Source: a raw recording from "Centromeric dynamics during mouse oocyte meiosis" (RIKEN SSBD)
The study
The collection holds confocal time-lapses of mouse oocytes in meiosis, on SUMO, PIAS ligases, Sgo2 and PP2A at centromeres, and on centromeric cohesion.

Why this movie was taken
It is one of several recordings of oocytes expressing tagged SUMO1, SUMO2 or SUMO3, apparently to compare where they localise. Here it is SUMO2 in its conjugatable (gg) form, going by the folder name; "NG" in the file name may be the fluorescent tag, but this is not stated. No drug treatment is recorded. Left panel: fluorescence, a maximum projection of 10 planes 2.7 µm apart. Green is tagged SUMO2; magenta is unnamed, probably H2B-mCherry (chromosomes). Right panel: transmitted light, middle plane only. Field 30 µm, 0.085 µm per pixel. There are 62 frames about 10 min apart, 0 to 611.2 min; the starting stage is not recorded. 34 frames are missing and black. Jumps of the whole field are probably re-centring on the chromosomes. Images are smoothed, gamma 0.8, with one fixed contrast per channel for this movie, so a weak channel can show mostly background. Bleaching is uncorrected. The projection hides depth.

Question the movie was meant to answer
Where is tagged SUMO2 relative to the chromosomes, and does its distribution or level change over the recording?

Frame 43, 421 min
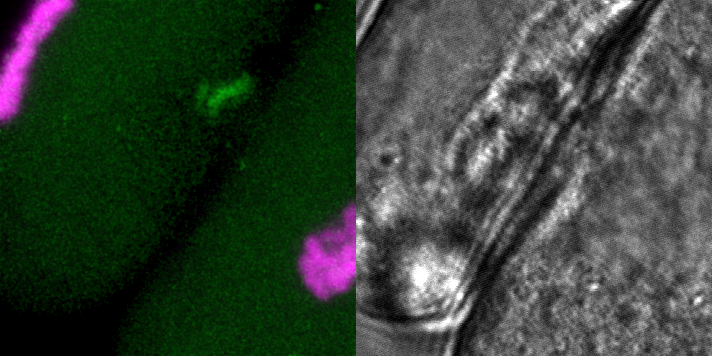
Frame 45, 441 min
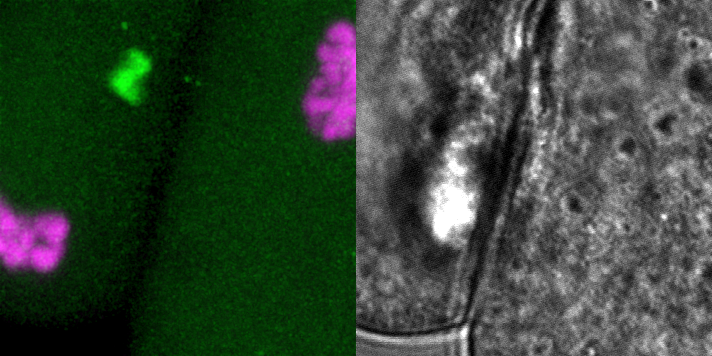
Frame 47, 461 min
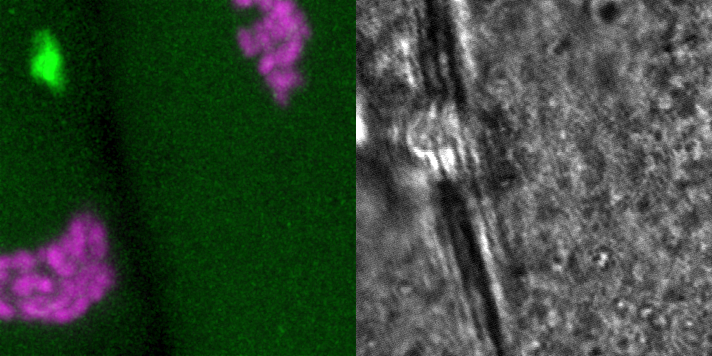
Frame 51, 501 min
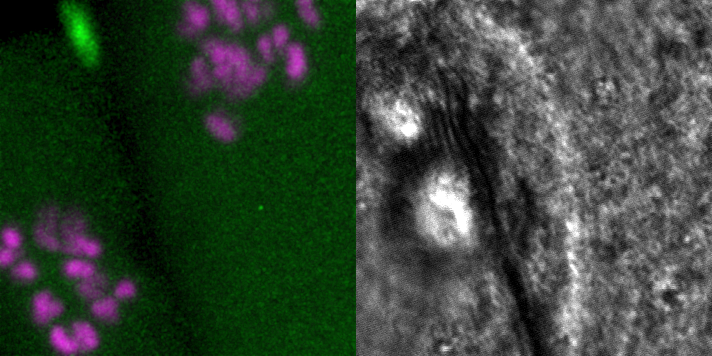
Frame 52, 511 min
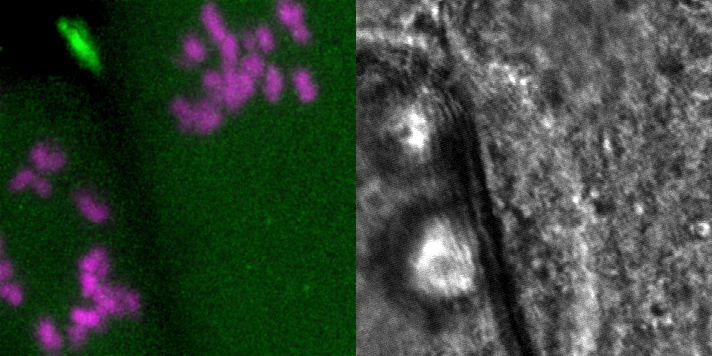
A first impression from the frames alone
SUMO2 builds a dense body in the midzone that matures from two strands to one rod. Seen: SUMO2 appears as two thin strands at 421 min, a block at 431, a much brighter two-lobed body at 441, a tapered body at 461 and a slim rod at 481-521 min. Bulk cytoplasmic SUMO2 changes little while the body brightens, so the build-up is local. Known: midzone proteins bundle into a midbody after anaphase, and the earlier notes cite fixed oocytes in which SUMO-2/3 was not with Aurora B at the midzone. Inference: a different set of midzone proteins is SUMO-modified in telophase I, or free SUMO2 is captured non-covalently by SUMO-binding proteins. The rod's later narrowing with loss of signal would suggest ordered removal or deSUMOylation. The background does not predict this structure.

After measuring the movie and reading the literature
Tagged SUMO2 gathers where the polar body pinches off
In six of six recordings of dividing mouse egg cells (four with tagged SUMO2, one each with SUMO1 and SUMO3), the tagged protein gathered after chromosome separation in a dense body near the junction of egg and polar body, most likely the midbody, although no control shows whether SUMO attachment is what puts it there.

What could not be tested comes first. No movie offered has conjugation-dead SUMO, a tag alone, or a midbody or tubulin marker, and depth is lost in projection. Midbody identity is therefore inferred, and the cause of the signal is open.

After anaphase I the oocyte cuts itself from the first polar body and its spindle midzone compacts into a midbody. In this movie tagged SUMO2 fills a body in that place: not detected at frame 40, visible at 43, dense by 45. Its summed signal rises 4.4-fold between frames 43 and 47 while the field median rises about 1.3-fold, with almost no red in it. Local accumulation is shown. A comparable dense body appears in five of five other movies: three SUMO2, one SUMO1, one SUMO3. L11 is cut by the image edge and L21 rests on one frame. Early onset was caught in only two of six; in L8 none was seen four to eight frames after separation, whether late or out of view.

The two-strands-to-rod story is weak. Frame 43 shows one ridge with a dimmer end patch. From frame 45 clipping hides detail. Projected width falls from 3.5 to about 2 um, but the body also turns. The sequence repeats in none of three SUMO2 replicates. Round outlines in L13 and L21 and a hollow one in L5 suggest a plate seen at various angles. Its angle to the chromosome axis varies from 45 to 90 degrees, so this fits only loosely. Projection can produce the change of shape; it is unlikely to produce the body itself in six of six.

Ordered removal is not supported, nor excluded. Signal falls after frame 47, then partly recovers by 53, and the body probably leaves the field. It persists in L13 and, with a 12% fall, in L8; it is lost in SUMO1 L5, possibly by depth.

Conjugation, capture by SUMO-binding proteins, and trapping of overexpressed protein all remain possible. The last is not trivial: three SUMO forms behave alike and bulk protein is rising.

Nearest in print, SUMO at somatic midbodies is already stated (PMC7390632). Worm oocytes have SUMO in the early anaphase I spindle (PMC6679583). The mouse meiotic midbody is described, without SUMO in the passages returned (PMC10654508). Endogenous SUMO-2/3 was seen only on chromosomes at anaphase I (PMC11496499); telophase I was not listed. The source paper was not found and may show this.

Verdict: a real, repeated accumulation, most likely in the meiotic midbody; a new case of a known kind.

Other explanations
1. Covalent SUMOylation of midzone/midbody proteins, about 55%. For: conjugatable SUMO; KIF4A is SUMO2-modified in human cells. Against: untested here; Aurora B-SUMO declines after anaphase in human cells (abstract).
2. Non-covalent capture by SUMO-binding proteins, about 20%. Untested.
3. Overexpressed tagged protein held in a dense midbody whatever its SUMO chemistry, about 25%. For: bulk still rising, three SUMO forms alike, endogenous SUMO-2/3 reported only on chromosomes at anaphase I. Against: enrichment 11-39 times local background once bright in L13 and L8; but only 4-6 times in the main movie and 3-4 in L5 up to frame 57.
4. Ordered removal or deSUMOylation, about 15%. For: sum falls in main between 47 and 51; L5 falls 332, 182, 14, none in frames 57-60. Against: main rises again by 53 and is clipped; L13 goes 336 to 408 (52-59) and L8 461 to 406, a 12% fall (58-63). Loss of focus or field not ruled out in main or L5.
5. Bleed-through: excluded in main. In L13, L8 and L11 red in the body is 11-50, from overlap with chromosomes or green spill; chromosomes with red above 200 give green of only about 20-27, so red does not make the body.
6. Chance overlap in projection or a drifting aggregate: under 3%, given 6 of 6.

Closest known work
Nearest: PMC7390632 (opened, passages) states that SUMO accumulates at the midbody in cytokinesis, citing earlier work, and that KIF4A is SUMO2-modified. Same: SUMO at the midbody. Differs: human somatic cells. What is left as new: live occurrence in mouse oocytes, disc-like outlines in some views, and persistence in 2 oocytes.
PMC6679583 (opened, passages): live GFP::SUMO in worm oocytes is in rod-like central-spindle structures in early anaphase I and leaves by late anaphase. Same: SUMO between separating chromosomes in female meiosis. Differs: early and transient.
PMC10654508 (opened, passages): mouse oocyte meiotic midbody with PRC1 discs, MKLP1 ring and cap, retained at MII. Same: place and timing. Differs: no SUMO in the passages returned.
PMC11496499 (opened, passages): fixed mouse oocytes, endogenous SUMO-2/3 only on chromosomes at anaphase I. Apparently opposite; telophase I is not among the stages listed.
PMC4616058 (opened, passages): SENP3 between separating chromosomes and spindle minus ends at anaphase-telophase I. Different observation.
PMC4268692, PMC9913629 (abstracts only): worm mitotic SUMO; Aurora B-SUMO falling after anaphase.

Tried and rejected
Transmitted-light registration of frames 53 and 58 gave correlations of 0.25-0.43, too weak, so the polar-body edge was used. A first run failed on a software argument. Angles are not used where k-means split one chromosome set (L13 frame 52, L8 frame 57) or only part of a faint disc was fitted (L13 frame 46). Background ratios above 100 at main frames 52-53 are meaningless, the ring being outside the cells. L11 sums are not used (edge). Brightness was not compared between movies because scaling differs.

